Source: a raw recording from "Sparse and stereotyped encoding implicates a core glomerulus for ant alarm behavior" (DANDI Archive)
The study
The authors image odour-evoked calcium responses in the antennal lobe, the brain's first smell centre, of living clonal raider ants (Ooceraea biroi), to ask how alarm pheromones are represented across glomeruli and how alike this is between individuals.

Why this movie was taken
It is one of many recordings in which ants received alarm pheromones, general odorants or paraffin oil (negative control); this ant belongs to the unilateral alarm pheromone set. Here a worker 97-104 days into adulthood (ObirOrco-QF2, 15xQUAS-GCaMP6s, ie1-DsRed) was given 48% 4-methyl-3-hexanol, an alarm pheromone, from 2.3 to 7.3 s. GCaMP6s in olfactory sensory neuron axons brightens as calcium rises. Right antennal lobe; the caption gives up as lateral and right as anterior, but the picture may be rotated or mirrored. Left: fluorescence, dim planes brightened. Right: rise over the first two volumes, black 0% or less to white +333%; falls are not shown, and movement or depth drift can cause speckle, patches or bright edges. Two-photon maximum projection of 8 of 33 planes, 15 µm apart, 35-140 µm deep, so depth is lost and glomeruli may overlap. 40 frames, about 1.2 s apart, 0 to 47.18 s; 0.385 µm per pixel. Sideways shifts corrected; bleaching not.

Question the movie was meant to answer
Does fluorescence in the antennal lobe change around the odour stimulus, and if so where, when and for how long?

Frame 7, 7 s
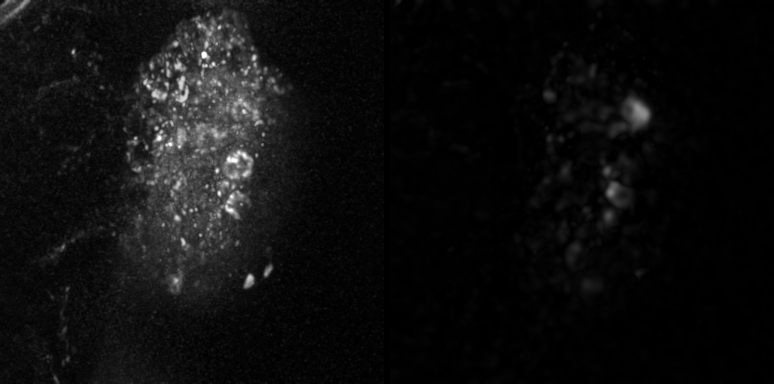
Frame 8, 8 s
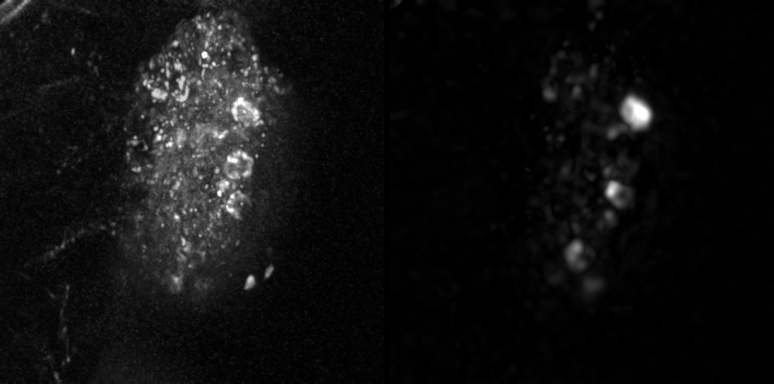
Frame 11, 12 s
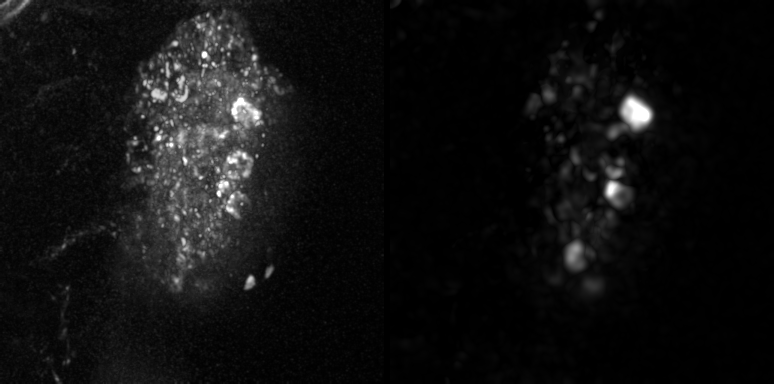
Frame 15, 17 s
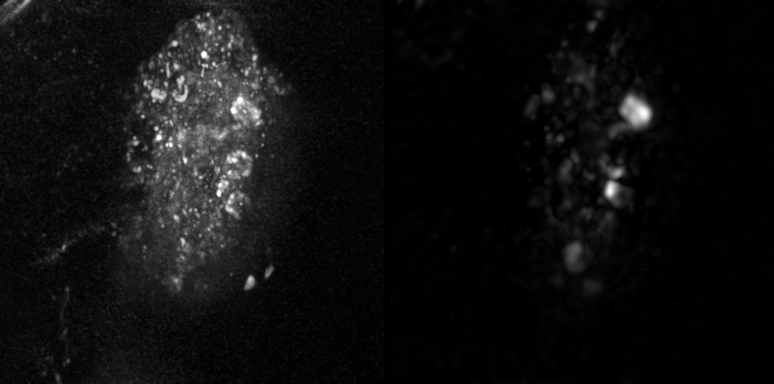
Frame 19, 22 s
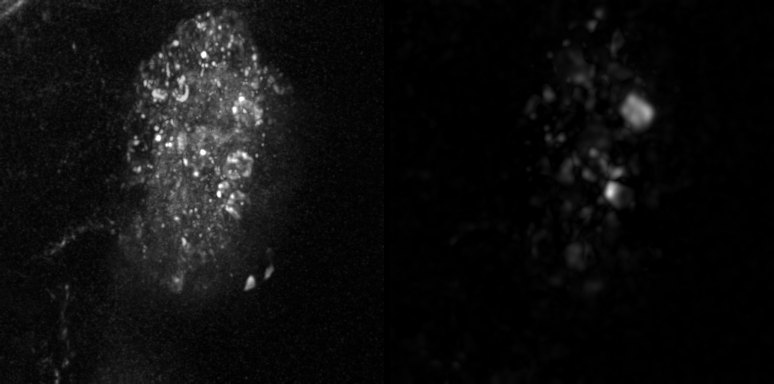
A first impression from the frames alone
Terminal calcium outlasts the valve pulse by tens of seconds and recovers at a different rate in each glomerulus. Seen in frames: all three rise together at about 6 to 7 s and peak at about 10 to 11 s. By the earlier note estimates, the farther glomerulus reaches a quarter of its peak at about 22 s, the edge at about 30 s and the bright side of the middle one at about 39 s. Peak size does not predict the order: the edge is the strongest (clipped) but recovers before the middle. Established: GCaMP6s usually decays within a second or a few after strong firing, so indicator kinetics alone are unlikely to explain this. Inference: lingering odour should reach all receptors together, so the spread suggests differences in receptor sensitivity, odorant unbinding, prolonged firing, calcium clearance or presynaptic inhibition. Persistent input could keep alarm information available after the odour has gone. Drift after about 24 s and clipping of the edge peak blur the exact durations.

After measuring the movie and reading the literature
Some ant smell-centre spots stay lit longer
In two trials of one ant, three spots in the smell centre stayed bright for 10 to 30 seconds after a five-second puff of alarm pheromone and faded in the same order, but whether the odour lingered or the nerve endings recovered at different speeds was not tested.

Odour at the antenna, dose and unclipped raw planes could not be examined, so the cause is open. What is seen is this. In one clonal raider ant, olfactory axons in three spots brightened near the end of a five-second 4-methyl-3-hexanol pulse, peaked at 9.7-10.9 s and took tens of seconds to recover. In 2 of 2 trials of that ant the farther spot faded first, then the edge, then the bright side of the middle: quarter times 24.7, 29.9, 38.1 s and 20.7, 26.7, 33.2 s. One other ant shows a similar order by position only; three further movies do not test it.

Could the display have made it? In part. The edge peak is fully clipped, which lengthens its apparent decay. The right panel takes the largest change among eight planes, so units may overlap: the dim side of the middle recovers about as early as the farther spot. The bright side wanders by up to 58% in a weak-odour movie of the same ant, and a constant offset of that size would erase its lead over the edge at quarter peak in the main movie. Fast farther against slow middle survives all these checks, and the middle's half time stays longest.

The reader suggested several cellular causes. A fading odour read through different sensitivities is a simpler one: it beats separate exponential fits in both trials and is not rejected in the main movie (23% of simulations as extreme). But it is rejected in trial 2 (0 of 60), where the middle keeps extra slowness. Nor does onset time track decay: rank correlations are -0.3, -0.7 and -0.03, and in the other ant the slowest spot also rises last, though planes are scanned up to 1.2 s apart. I therefore hold the shared-drive account at about 0.45, glomerulus-specific recovery on top of it at about 0.35, and measurement as the main cause at about 0.2. That alarm information outlasts the odour is untested.

The source paper could not be opened. The nearest opened paper, from the same group, describes plotted time series for alarm pheromones, including earlier 90-day-old ants, and reports a slower decline of one glomerulus to 3-hexanone with age. In flies, receptor-dependent prolonged firing, varied post-odour axon calcium and longer firing after intense odour are known. What is left is a decay ranking for one pheromone in one ant: a new case of a known kind, of modest interest.

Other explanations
1. Glomerulus-specific recovery on top of a shared fading drive (receptor shut-off, terminal clearance, presynaptic inhibition), about 0.35. For: trial 2 rejects a purely shared decline; receptor-specific prolonged firing is known in fly Or42b (PMC4735300) and presynaptic GABA receptors shape fly terminals (PMC4994068). Against: not needed in the main movie; one dose; clipping. These causes cannot be told apart here.
2. Measurement as the main cause of the ranking (clipping, overlapping depths, choice of brightest plane, depth drift, two-volume baseline), about 0.2. For: clipped edge, split middle, wandering middle ROI, 58% offset erases the main edge-middle gap at quarter peak. Against: same order in a steadier trial; farther-middle gap survives.
3. GCaMP6s kinetics alone: unlikely for 7-16 s fitted constants (established knowledge); saturation is included above.
4. 'Alarm information kept after the odour has gone': not tested, because odour removal was not shown.

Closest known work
Nearest: PMC11265976 (opened, passages): same species, indicator and group; time series per glomerulus; 3-hexanone response in PGb 'declined more slowly' in old ants. Left as new: only the ranking of decay among spots for 4-methyl-3-hexanol, in one ant.
PMC4735300 (opened, passages): fly Or42b fires for minutes after a 0.5 s pulse; Or59b and Or22a do not for methyl propionate. Same: receptor-dependent persistence. Differs: spikes, much longer.
PMC5960692 (opened, passages): fly ORN axon calcium has on, off and prolonged responses after PID-checked pulses, though most positive responses fell rapidly.
PMC4994068 (opened, passages): intense odour prolongs fly OSN firing; GABA receptors sharpen terminals.
PMC6581506 (opened, passages): sustained ORN terminal calcium and saturation at high dose during stimulation.
PMC2841603: not opened; Camponotus calcium imaging.

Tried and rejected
Random ROI placement and general speckle as cause: rejected. Local offset at the middle: rejected for middle-farther, not for middle-edge at quarter peak. Single shared exponential: fits worst (AIC -693.9, -623.7). Shared drive with sensitivities: kept in main, rejected in trial 2. Onset as evidence for sensitivity, which I used in my first draft: withdrawn, since ranks are not significant and other3 goes the other way. Left panel: partly usable; its dim-middle trace is corrupted and late values go negative. Exponential fits in other3 were unstable for some ROIs. Bilateral homologues: not assignable. Late piecewise slopes: too few points.
Not runnable: unclipped single raw planes, odour at the antenna, dose series, paraffin oil.

